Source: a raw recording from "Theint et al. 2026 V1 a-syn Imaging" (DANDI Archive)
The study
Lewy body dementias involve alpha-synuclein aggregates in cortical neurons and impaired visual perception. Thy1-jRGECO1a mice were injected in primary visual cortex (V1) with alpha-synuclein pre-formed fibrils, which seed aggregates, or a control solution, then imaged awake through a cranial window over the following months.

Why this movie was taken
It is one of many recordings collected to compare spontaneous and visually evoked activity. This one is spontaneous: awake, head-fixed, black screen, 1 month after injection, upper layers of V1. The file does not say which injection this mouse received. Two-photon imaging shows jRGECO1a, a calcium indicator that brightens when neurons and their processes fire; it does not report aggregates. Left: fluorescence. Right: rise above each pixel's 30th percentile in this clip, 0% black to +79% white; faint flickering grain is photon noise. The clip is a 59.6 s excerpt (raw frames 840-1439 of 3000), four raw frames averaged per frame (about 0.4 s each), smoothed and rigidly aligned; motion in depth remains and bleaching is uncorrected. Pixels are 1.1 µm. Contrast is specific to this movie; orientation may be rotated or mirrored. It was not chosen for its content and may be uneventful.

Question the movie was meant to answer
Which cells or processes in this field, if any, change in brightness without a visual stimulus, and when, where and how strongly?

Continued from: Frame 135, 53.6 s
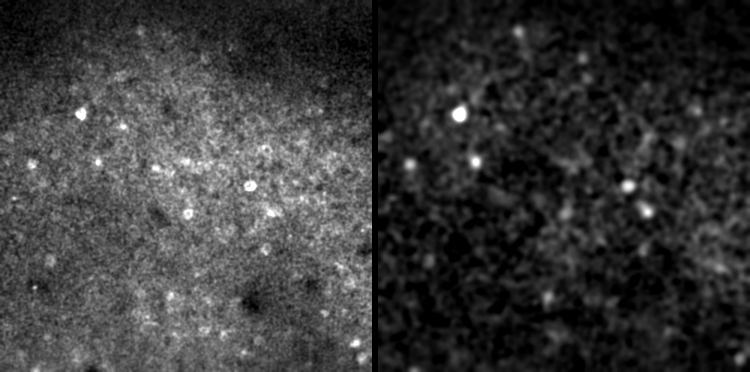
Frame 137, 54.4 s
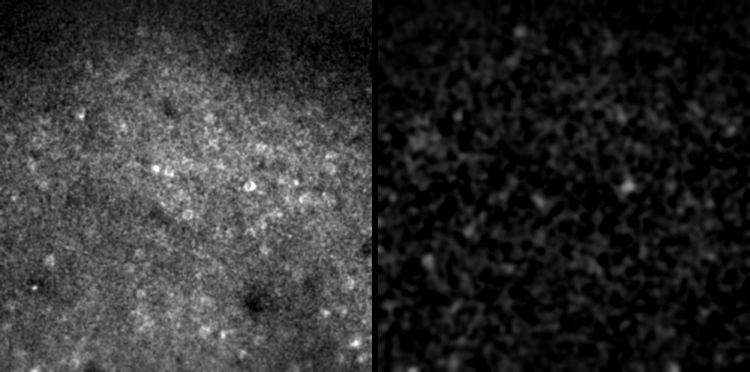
The loose cluster of pyramidal-cell firing ends within about 0.8 s, at different speeds in different cells. The ring right of centre is near the top of the scale at 53.6 s, still strong at 54.0 s and moderately raised at 54.4 s, and it stays a sharp ring throughout. This slow fall outlasts the indicator's own clearance, so the cell probably keeps spiking for about a second. The upper ring of the upper-left pair falls faster, reopening into a ring at 54.0 s and only modestly above its surroundings by 54.4 s.

The left neighbour and the profile just below the right-hand ring lose most of their rise in one step, as expected after a short burst. The left neighbour is barely visible at rest, so its disappearance is simply a return to its usual level and does not argue against firing.

The weak field-wide lift persists at 54.0 s and has mostly gone by 54.4 s, while the tissue texture is unchanged. Shared input may have subsided, but an overall change in signal cannot be excluded.

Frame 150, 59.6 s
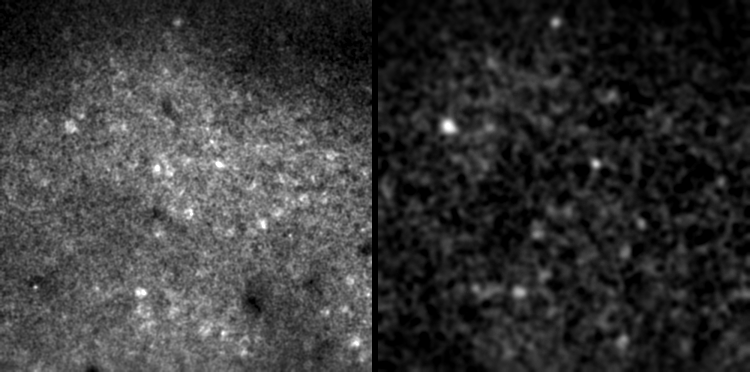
Pyramidal cells resume almost at once after the cluster, then fire one after another, and the clip ends as it began, with sparse, staggered activity. At 54.8 s the upper of the two upper-left rings flares again, with a profile left of centre and one on the right that stays raised to 56.0 s. The left-margin cell, active at 0.0 and 42.4 s, rises at 56.4 s, comes close to the top of the scale at 56.8 s and is back to baseline by 57.6 s. Its graded rise and fall make this a spike burst rather than a focus change. The whole field is dimmest at 58.0-58.4 s.

At 58.8 s the left member of the left-of-centre pair flares to near the top of the scale while its partner hardly changes, which favours renewed spiking in that cell. It is fading toward baseline by 59.6 s, when the active set has changed: the lower of the two upper-left rings now exceeds the scale, with weaker rises near the upper margin, near the centre and in the lower field. The whole field brightens by about 6% again, perhaps from shared input or arousal. Nothing here reveals which injection the mouse received.

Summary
In upper-layer V1, jRGECO1a reports calcium entering mainly pyramidal cells as they spike; recurrent input and arousal can drive this firing without a visual stimulus. Over 59.6 s the cells fired sparsely and in turn, without a population-wide burst. Single profiles, mostly 10-14 µm and probably somata, brightened for about 0.4-2 s. Loose clusters formed around 13.6-14.4, 24.0-24.4, 35.2, 38.8-40.8 and 53.6-54.8 s, separated by quiet spells such as 26.8-27.2, 42.0 and 49.2-50.0 s. Outside the period of movement near 36 s, cells were co-active more often than expected if each fired independently.

Some cells were active repeatedly: the lower of two upper-left rings (0.8, 3.6, 38.8-40.8 and 59.6 s), the left member of the left-of-centre pair (1.2, 20.4, 40.4, 44.4, 47.6 and 58.8 s), the near-centre profile (6.0, 12.0, 13.6 and 17.6 s), the lower-left profile (33.2, 36-37, 38.8 and 41.2 s), the left-margin cell (0.0, 42.4 and 56.8 s) and the right-edge cell (0.8, 34.0, 40.8 and 48.4 s). The whole field brightened by 5-10% with many clusters and often fell again within 0.4 s. Vessel shadow and dim margins changed too, so this is not a local neuropil signal.

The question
Largely answered. Individual profiles across the field do brighten without a stimulus, and the strongest roughly double or exceed the +79% scale. The most secure show graded rise or decay, such as the lower upper-left ring at 2.8-4.8 s, the right-hand profile at 28.4-29.6 s and the left pair member at 40.4-41.6 s. In Thy1-jRGECO1a mice the signal halves in about 0.11-0.18 s [PMC6181368], so one-frame flares fit brief bursts and longer signals suggest continued spiking. The tissue visibly moves only around 34.4-38 s, most at 36.4 s, with a slight change near 14 s. Elsewhere no field-wide focus change is evident, though small local ones remain possible. The scale's ceiling hides peak sizes, and 0.4 s frames blur brief bursts. The movie cannot show the injection, aggregates or any disease effect.

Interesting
1. The left-of-centre pair differs: one member flares repeatedly while its partner, bright at rest, hardly changes. Adjacent cells may receive different input, or the partner may have high resting calcium or jRGECO1a trapped in lysosomes, which raises resting fluorescence and reduces responses [PMC4846379]. I am confident of the difference, not its cause. Simultaneous two-plane imaging and targeted patch recording would test it.

2. Loose clusters alternate with lulls, and the whole field is brighter when more cells are active. Arousal or shared cortical input could gate firing. I am fairly confident of the clustering, less so of its cause, because an overall change in signal could add to it and there are few episodes. Pupil, running and local field potential recordings would test it.

3. The one clear movement, near 36 s, overlaps a cluster and the lower-left cell's long run of bursts. A posture change or running could move the brain and drive firing together. The movement is seen; its behavioural link is a guess. Body video and a calcium-insensitive second fluorophore, or volumetric imaging, would separate them.

